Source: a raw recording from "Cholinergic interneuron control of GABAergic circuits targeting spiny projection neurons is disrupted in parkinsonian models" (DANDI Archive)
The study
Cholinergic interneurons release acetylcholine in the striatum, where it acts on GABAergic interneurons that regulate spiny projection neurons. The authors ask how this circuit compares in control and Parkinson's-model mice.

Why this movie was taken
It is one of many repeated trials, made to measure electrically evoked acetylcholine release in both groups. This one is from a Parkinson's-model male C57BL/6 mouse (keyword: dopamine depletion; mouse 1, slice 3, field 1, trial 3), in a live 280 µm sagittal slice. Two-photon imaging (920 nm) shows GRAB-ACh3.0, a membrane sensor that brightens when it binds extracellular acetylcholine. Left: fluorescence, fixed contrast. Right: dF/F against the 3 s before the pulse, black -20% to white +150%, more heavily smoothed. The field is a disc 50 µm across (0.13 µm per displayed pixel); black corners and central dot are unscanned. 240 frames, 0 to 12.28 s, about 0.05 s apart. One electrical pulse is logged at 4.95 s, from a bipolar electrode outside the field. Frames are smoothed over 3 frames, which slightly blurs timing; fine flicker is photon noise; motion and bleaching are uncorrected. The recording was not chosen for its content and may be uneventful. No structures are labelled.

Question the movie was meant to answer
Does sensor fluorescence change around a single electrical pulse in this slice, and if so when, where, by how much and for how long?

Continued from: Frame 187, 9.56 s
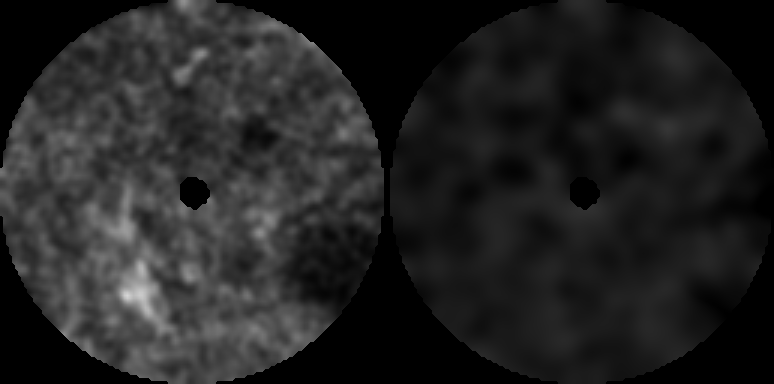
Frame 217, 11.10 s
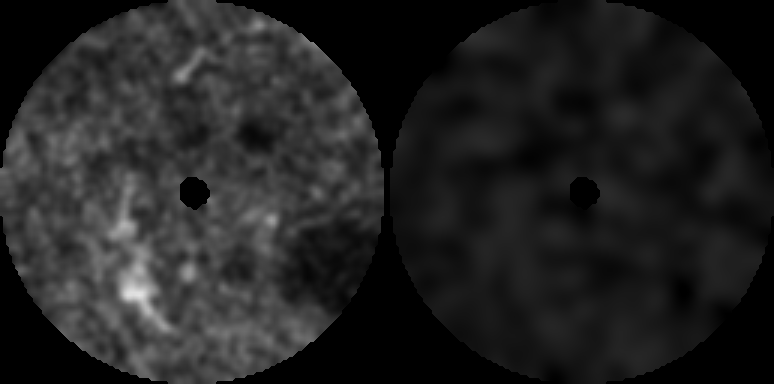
Acetylcholine sensing stays just below its pre-pulse level up to 6.1 s after the pulse, and the sampled frames show no second synchronous release from the cholinergic terminals. The sensor's dF/F remains near -8 to +2% over most of the neuropil. A faint band beyond the smaller gap at 10.58 s is gone by 10.84 s, and a spot beside the centre at 10.84 s has faded by 11.10 s. Such brief, shifting patches match photon noise, unlike the stronger patches of the first second after the pulse, although unsynchronised release from single terminals could hide beneath it.

The slight dip does not recover and deepens by less than 1% in this interval. That slow, steady course fits bleaching or drift, but it is too small to exclude a slightly lower cholinergic tone. The strands and both gaps persist, so the tissue remains in focus. Here, one pulse produced a transient of one to two seconds and no detectable sustained rise.

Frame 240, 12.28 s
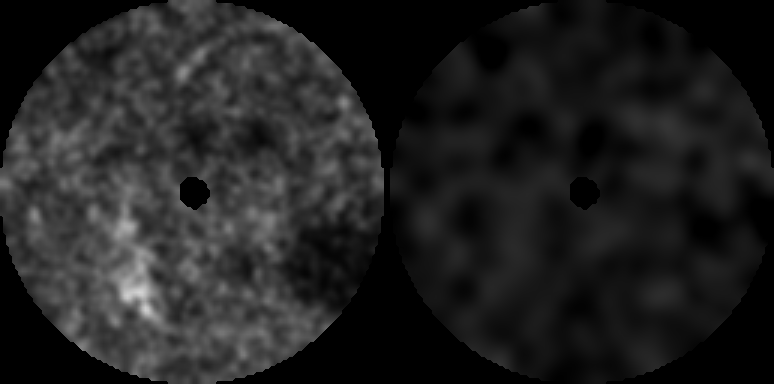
Acetylcholine sensing stays just below its pre-pulse level to the end of the recording, 7.3 s after the pulse, with no second synchronous release in the sampled frames. The sensor's dF/F remains near -10 to +2% over most of the neuropil. A faint rise of about +5 to +15% recurs around the smaller gap between about 11.5 and 12.28 s. Its shape changes, and at the end a dip lies beside it, so noise in dim tissue or slight movement is likelier than local release. The coarser final pattern may reflect less smoothing at the recording's end.

Overall, one pulse drove a near-synchronous, field-wide rise to about +85 to +105%, peaking within 0.1 s and halving about 0.2 s later. A slower tail followed from about 5.5 s, with local patches that brightened again until about 6.2 s, and the field neared rest by 6.5 to 7 s. The cholinergic axons in this dopamine-depleted slice therefore release strongly to one pulse, and some probably released again out of step. Whether this differs from control, or how interneurons respond, this trial alone cannot show.

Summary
Striatal cholinergic interneurons release acetylcholine from densely branched axons, and acetylcholinesterase clears it quickly. The membrane sensor reports the balance, limited by its own unbinding. From 0 to 4.83 s no synchronous release appeared; fluorescence slid from about +6% to -1%, mostly in the first 2 s, probably through bleaching, and unsynchronised tonic release could be hidden. Around the 4.95 s pulse, acetylcholine rose across the neuropil, probably because many axons fired together. The apparent start at 4.88 s and the early central lead are effects of smoothing and scan order; other trials share them. The signal peaked at 4.98 to 5.04 s and halved by about 5.24 s. From 5.5 s the decay slowed, and until about 6.2 s several patches brightened again, probably from axons releasing out of step. The field neared rest at 6.5 to 7 s, with no second synchronous release, then sat slightly below baseline, continuing the earlier slide. The larger dark gap, probably a cell body or fibre bundle, responded little, as did an oval over the brightest strand.

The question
Yes, clearly for this trial. Sensor fluorescence rose around the pulse across nearly all of the neuropil, to about +85 to +105% dF/F (rim up to about +115%). The rise shows at 4.88 to 4.98 s, the peak at 4.98 to 5.04 s, and the fast decay at 5.09 to 5.45 s. A slower phase held near +13 to +16% until 5.81 s, fell to about +5 to +13% by 5.96 s and to 0 to +6% by 6.47 s. Local patches climbed back to about +25 to +34% between 5.5 and 6.1 s. At the peak the larger gap stayed near +15 to +30% and the oval near +25 to +45%. Exact latency is only partly answered, because smoothing blurs onset. One Parkinson's-model trial cannot show whether release differs from control, nor prove that the signal depends on action potentials.

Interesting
1. The brightest strand responds weakly. At rest it is about twice as bright as the neuropil, yet its absolute rise is only about half as large, so extra inert fluorescence alone does not explain it; responsive membrane is also scarce there. It may be a cell body or process with internal sensor or autofluorescence. I am fairly sure of the weak response, unsure of the cause. Saturating acetylcholine would test its responsiveness; imaging without sensor would test autofluorescence.

2. After the shared transient, release becomes local. One patch near the rim rose from about +25 to +34%, and a band about 20 µm long from about +12 to +25%, while the field fell. I am fairly sure these are not noise, since no pre-pulse flicker is as strong, and another field of this slice shows similar late patches; whether they are resumed firing or delayed release is a guess. Repeated trials, and blocking spikes after the pulse, could tell.

3. The fast decay follows a quarter-second time constant, then a slower phase appears from 5.5 s, even away from the brightest patches. Sensor unbinding may set the main phase; slower clearance and scattered release may feed the tail. In other striatal slices, blocking acetylcholinesterase prolongs this sensor's signal (PMC13449880). Confidence is good for both phases, low for their causes. Partial enzyme inhibition, a faster sensor and unstimulated bleaching controls could separate these.

